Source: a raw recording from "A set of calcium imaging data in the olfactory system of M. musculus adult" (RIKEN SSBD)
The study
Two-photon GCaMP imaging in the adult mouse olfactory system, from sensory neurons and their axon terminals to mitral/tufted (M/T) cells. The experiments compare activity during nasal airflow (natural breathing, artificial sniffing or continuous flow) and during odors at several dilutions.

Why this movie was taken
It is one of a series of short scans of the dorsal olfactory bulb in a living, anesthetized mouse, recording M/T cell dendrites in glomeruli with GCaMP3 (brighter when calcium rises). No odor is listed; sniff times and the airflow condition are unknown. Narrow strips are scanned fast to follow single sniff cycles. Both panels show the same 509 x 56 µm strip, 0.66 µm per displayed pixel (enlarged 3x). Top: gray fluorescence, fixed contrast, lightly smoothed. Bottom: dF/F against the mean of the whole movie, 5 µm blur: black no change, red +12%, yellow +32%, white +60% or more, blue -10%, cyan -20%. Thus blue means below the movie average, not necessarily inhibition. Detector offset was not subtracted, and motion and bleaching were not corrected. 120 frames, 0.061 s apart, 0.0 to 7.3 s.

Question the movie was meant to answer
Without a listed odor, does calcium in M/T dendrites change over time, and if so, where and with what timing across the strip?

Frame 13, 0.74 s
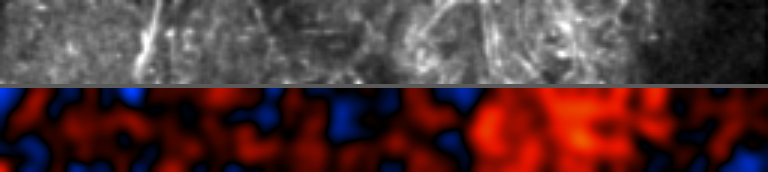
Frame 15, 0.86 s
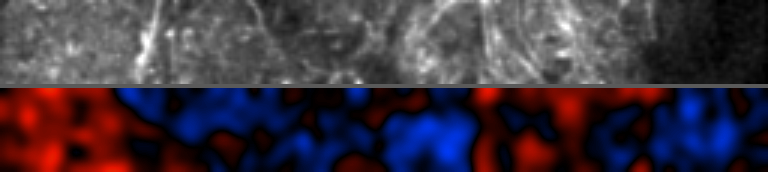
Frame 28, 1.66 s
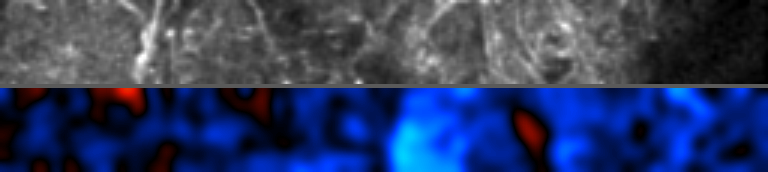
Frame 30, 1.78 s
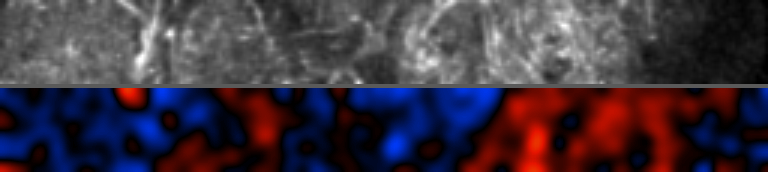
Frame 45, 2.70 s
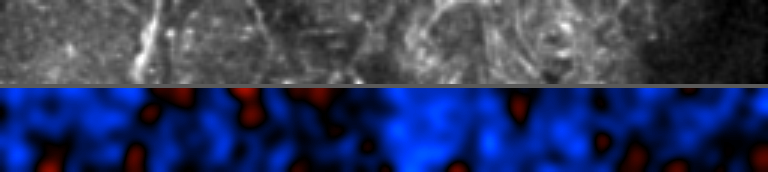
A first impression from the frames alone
Fixed order within each cycle: looping dendrites peak about 0.04-0.08 s after the tufts. Seen: at 2.15-2.21, 3.56-3.68, 5.03-5.09, 6.07-6.13 and 6.44-6.56 s the tufts brighten first, and the looping dendrites peak about a frame later and often fade later (at 6.63 s they are still bright while the tufts are already below average). Known: glomeruli differ in sniff phase, and mitral cells lock later than tufted cells in other work (PMC7378796). Inference: the neighbours share one clock but differ in input phase, cell type or calcium clearance. A brightness change common to the whole frame cannot produce this order, but rocking of the tissue through focus could.

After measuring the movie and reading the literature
Neighbouring dendrite patches peak at different rhythm moments
In one movie of a mouse olfactory bulb with no odor listed, a patch of looping output-neuron dendrites brightened after the patch beside it in 20 of 21 cycles of a shared rhythm, by about 50 milliseconds on average, perhaps because neighbouring glomeruli respond at different moments of each breath.

First, what could not be tested or went the other way. The movie has no calcium-insensitive marker, airflow trace or cell-type label, so movement through focus, the link to breathing and mitral versus tufted identity are untested. A motion control also went against a calcium reading: regressing measured image shift and sharpness out of both traces removes the lag (51 to -10 ms), which randomly shifted regressors never did in 500 runs.

What is seen is firm. Two adjoining dendrite patches brighten with a shared rhythm of about 2.8 per second. The looping patch peaks later in 20 of 21 cycles, ties in 1 and is never earlier. In unfiltered frames it is later in 16, level in 4 and earlier in 1. The mean lag is 50 ms (34-66). Injected delays and the known vertical scan delay are read back correctly, so timing, filtering and noise do not explain it.

Two corrections to the first reader. The order is consistent but the lag is not: 0-15 ms early, about 80 ms late, with no significant trend (p = 0.054). And late fading is not special: trough, rise, peak and fall all shift by 33-55 ms, against slow calcium clearance.

The best reading is that neighbouring glomeruli have different preferred phases (about 70%). The lag steps at a visible border, halves of a patch agree, bright and dim pixels agree, and lateral registration leaves 50 ms unchanged. Movies 70 and 85 show similar steps elsewhere, in 20 of 20, 21 of 21 and 16 of 20 cycles; movie 85's step does not survive the motion control, while movie 70's large one does. Regions were picked after viewing the maps.

Breathing-locked axial movement remains a serious rival (20%). The image shifts in x in step with the signal (coherence 0.92), more than a motion-free synthetic movie does. The motion regression is ambiguous, because a rhythmic regressor can erase a real phase difference: a noise-free, motion-free synthetic movie lost its lag too (49 to 7 ms), though with noise added it did not (41-60 ms). Lateral movement itself is far too small to produce the signal.

Sniff-locking at diverse phases without odor is already in print (PMC7378796). The probable source paper, not opened, has phase coding in its title. This is a well-measured pair of an expected kind; a labile phase gap is unproven.

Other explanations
Main causes, exclusive, with the best explanation at 70%:
1) Breathing-locked axial movement, alone or mixed with activity: 20%. For: the measured x shift is locked to the tuft signal (coherence 0.92), and is bigger (band sd 0.055 displayed px) than in a motion-free synthetic movie (0.013 without noise, 0.037 with), so some real movement is likely; sharpness follows both signals (0.77, 0.72); removing the proxies removes the lag. The regression is hard to read: a regressor locked to the rhythm at another phase can erase real phase differences. In the noise-free synthetic movie, which has activity and no motion, x/y regression also cut the lag from 49 to 7 ms; with noise added it stayed at 41-60. Against: oscillation follows resting brightness (R2 0.65 loop, 0.50 tufts) rather than lateral gradients (0.07, 0.01), few opposite-sign pixels (0 and 0.4%), lateral registration changes nothing. Laplacian R2 of 0.35 and 0.20 does leave room for defocus.
2) Mitral-rich against tufted-rich patches: 7%. No label; published TC/MC timing is broader.
3) Slower calcium clearance: 2%. The rise is delayed as much as the fall.
4) Scan timing, filter or noise: 1%. Subtracting the dark margin raises the lag to 55-61 ms.

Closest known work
Nearest opened: PMC7378796 (passages and a section). Same: without odor, in anesthetized mice, TCs and MCs lock to sniffs at different phases, and most OSN glomeruli are sniff-locked. Differs: labelled somata and airflow traces, not two adjoining dendritic patches. Left as new: only this individual pair and its cycle-by-cycle count.
PMC6397951 (passages): glomerulus-specific odor onset latencies; prestimulus fluctuations shared within a glomerulus; interneurons.
PMC8059884 (passages): inhalation-linked glutamate onto MT tufts differs in latency between glomeruli, with odor.
PMC6597857 (passages): MTC timing diversity, mostly under odor; few clean-air responses.
PMC3610170 (passages): M/T odor responses sniff-locked under anesthesia.
PMC12236928 (opened for two words, no match).
Iwata et al. 2017: not opened.

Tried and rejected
Rejected as causes: scan-line timing, filter choice, noise and zero-lag surrogates, dark-margin subtraction, lateral shift (registration). No repeated frames. Not rejected: axial motion. Lag drift is suggestive, not significant; lag correlates with time 0.72, slow loop level 0.37, its slope 0.23. The third region (x 170-275) is a weak intermediate: later than the tufts in 14, tied 6, earlier 1 of 21; loop later than it in 14, tied 7, but raw frames mostly same (13 of 21). Its lag also vanishes with proxy regression. Far-left region not used (inst sd 137 ms). Data handling: the movie is a smoothed, enlarged, 8-bit gamma display; smoothing is spatial and described as light, and would blur a border rather than make a lag. Peak times below one 61 ms frame come from interpolation of band-passed traces, so single-cycle values are approximate; the unfiltered count (16/4/1) guards the order. Video compression between frames was not tested.

